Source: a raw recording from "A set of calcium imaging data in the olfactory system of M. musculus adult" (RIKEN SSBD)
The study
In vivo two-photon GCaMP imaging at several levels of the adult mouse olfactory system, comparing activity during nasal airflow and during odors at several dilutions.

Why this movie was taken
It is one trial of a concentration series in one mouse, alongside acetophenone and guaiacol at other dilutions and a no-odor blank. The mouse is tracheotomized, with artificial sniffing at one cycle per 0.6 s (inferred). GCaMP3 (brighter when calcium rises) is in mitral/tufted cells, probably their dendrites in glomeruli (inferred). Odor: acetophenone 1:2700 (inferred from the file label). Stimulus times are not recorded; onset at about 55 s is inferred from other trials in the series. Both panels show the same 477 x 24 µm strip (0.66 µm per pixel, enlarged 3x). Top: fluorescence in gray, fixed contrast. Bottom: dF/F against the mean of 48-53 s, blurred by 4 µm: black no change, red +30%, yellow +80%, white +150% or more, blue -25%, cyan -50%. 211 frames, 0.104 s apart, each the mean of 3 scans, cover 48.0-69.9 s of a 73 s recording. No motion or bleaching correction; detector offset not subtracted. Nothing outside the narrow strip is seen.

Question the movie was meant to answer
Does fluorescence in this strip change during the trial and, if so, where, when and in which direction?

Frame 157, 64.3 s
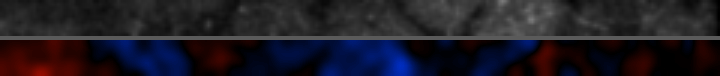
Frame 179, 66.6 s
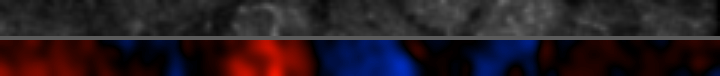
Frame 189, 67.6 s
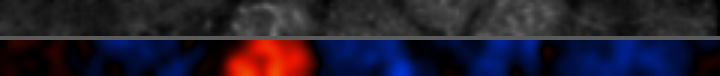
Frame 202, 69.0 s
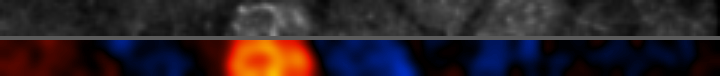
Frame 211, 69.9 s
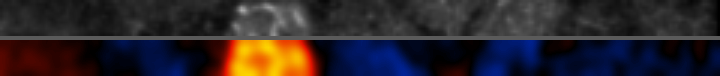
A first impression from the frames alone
One glomerulus reactivates alone, sniff by sniff, after its odor response has fully ended. Seen: the second leader's mitral/tufted tufts return to baseline by about 62.2-62.4 s, stay near or slightly below it to 64.7 s, then rise to about 10% at 66.1 s, 27% at 67.6 s, 47% at 69.0 s and 60% at 69.9 s. Early on they rise in steps about one sniff apart, with partial relapses between. After 69.0 s the relapses disappear and the signal holds. The border with the first late zone, which stays about 10% low, remains sharp. Known: rebound should shrink with time and residual odor should wash out, so growth some 11-15 s after response onset fits neither well. Inference: the glomerulus changes from bursts triggered by airflow to a self-sustaining state, perhaps external tufted cell bursting with electrical coupling. The background predicts no second event, and the 1:100 trial of the series lacks it.

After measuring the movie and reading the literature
One glomerulus relights seconds after its odor response
In one of five trials, one glomerulus (a knot where the output neurons for one type of smell sensor gather) went quiet after an odor and brightened again four to five seconds later, in steps timed to the artificial sniffs, while most neighbors stayed quiet; whether the odor caused it is unknown.

This is one event in one glomerulus, in one of five movies from one mouse. With no repeat of the trial, whether the odor caused it cannot be tested. Nor can its dependence on airflow, the number of cells involved, or external tufted bursting.

After acetophenone, glomerulus G2 returns to rest by about 62.5 s and dips slightly. From about 65.7 s, four to five seconds after the inferred odor end, it brightens to +0.61 at the end of the movie. The rise of 0.54 compares with at most 0.13 in the other 39 region-movie traces. Movement, saturation and repeated frames do not explain it. Averaging three scans and blurring by 4 um cannot create it, but the excerpt hides its peak and duration.

The peaks fall close to the artificial sniffs. Sniff-frequency modulation exceeds shuffled increments over the whole rise, but not at 67-69 s, and its phase drifts. The first reader's self-sustaining phase after 69 s rests on fewer than two cycles and contains a dip. The brightening is relatively stronger in the rim than in the core, yet both start together. 'Alone' is nearly right: the leftmost glomerulus and E1 rise by about 0.03.

Leaking acetophenone should relight other zones, and guaiacol should relight the leftmost and x 420-470 glomeruli. Neither pattern appears. A trace of another odor remains possible.

The best explanation, at about 55%, is a slow switch in excitability. With the display black level restored, G2's resting level relative to its neighbor is 0.86-0.89 in files 1 and 4 and 1.06-1.12 in files 6, 7 and 9. The direction holds against all seven reference regions. If file numbers follow recording order, which is inferred, this movie caught the change. Against this, the trace ends well above either resting level, the later images are offset by about 1 um, and two later files match the reactivation pattern poorly before that offset is corrected.

The nearest opened paper reports rat mitral cells switching between long, respiration-entrained bursts and quieter periods, which odors can trigger (PMC4254087). Adjacent cells there burst asynchronously. What is left as new is one observation of a glomerulus-wide brightening after a silent gap, and a single richly branched cell is not excluded. Post-odor glomerular activity is also known, but anticorrelated with the odor response (PMC13066794). The probable source paper could not be read, so whether it plots this trial is unknown.

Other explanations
1. Delayed aftereffect caused by the odor (rebound or regenerative burst), about 20%. For: it follows an odor response by seconds. Against: absent at 1:100, where G2 was also strongly driven. One trial cannot test cause.
2. Late chemical input (leak, residue, contamination), about 15%. Against acetophenone: its other zones end at -0.10 to -0.01. Against guaiacol: the leftmost glomerulus and x 420-470 respond at least as strongly as G2 (0.88, 1.26, 0.77 at 1:100; 1.14, 0.73, 0.44 at 1:900) but end at +0.09 and -0.01 here. For: the leftmost glomerulus, guaiacol's best responder, does creep up by 0.03-0.09. An unknown odor selective for G2 is not excluded.
3. Brain-state or centrifugal modulation, about 7%. Expected to touch several glomeruli; small changes in the leftmost zone and E1 are the only hint.
4. Motion, focus or display artefact, about 3%. Against: stable registration, sharp border, agreement of both panels.

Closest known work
Nearest, PMC4254087 (opened; rat mitral cell recordings): all mitral cells fire in long bursts (means about 100-150 s) separated by quieter periods, most strongly respiration-entrained; odors given in silence often trigger prolonged bursts; bistability is discussed. Same: slow switching to a respiration-paced active state. Different: spikes of single cells, adjacent cells asynchronous, tracheotomized rats nearly silent (the present mouse had artificial airflow). Left as new: the brightening of a whole glomerulus after a silent gap, once.
PMC13066794 (opened; awake mouse glomerular mitral/tufted imaging): post-odor activity for seconds and more, but OFF patterns anticorrelated with ON; G2 was strongly ON and relit.
PMC3578271 (opened): OFF and rebound responses in juxtaglomerular cells; no spontaneous transients in glomerular neuropil except with deep breaths.
PMC3778317 (abstract only): basal forebrain stimulation raises mitral/tufted firing for 2-35 s.
Heyward 2001 (PMC6762867) could not be opened; Patterson 2013 and Pirhayati 2024 are known only as references in PMC13066794.

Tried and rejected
Drift or focus, saturation and repeated frames: not the cause. Acetophenone or guaiacol leak: wrong pattern. Accelerating growth: exponential barely beats a ramp. Rim-to-core spread, which my first draft proposed: withdrawn, since core and rim start together. Sniff locking throughout: significant overall and early, not at 67-69 s, with drifting phase. Display black level as the source of the two resting levels: tested by restoring it, and the difference survives but shrinks. Pattern regression of the later files improved with the reactivation pattern in files 6, 7 and 9 (R2 0.85-0.87 to 0.90-0.95), weak because shift was fitted and images are blurred. The plain pattern correlations went against a shared active pattern in Gua100 and Gua900 (0.43 and 0.39, lower than 0.69-0.75 for the Acp and blank images), before correcting their 1 um offset.

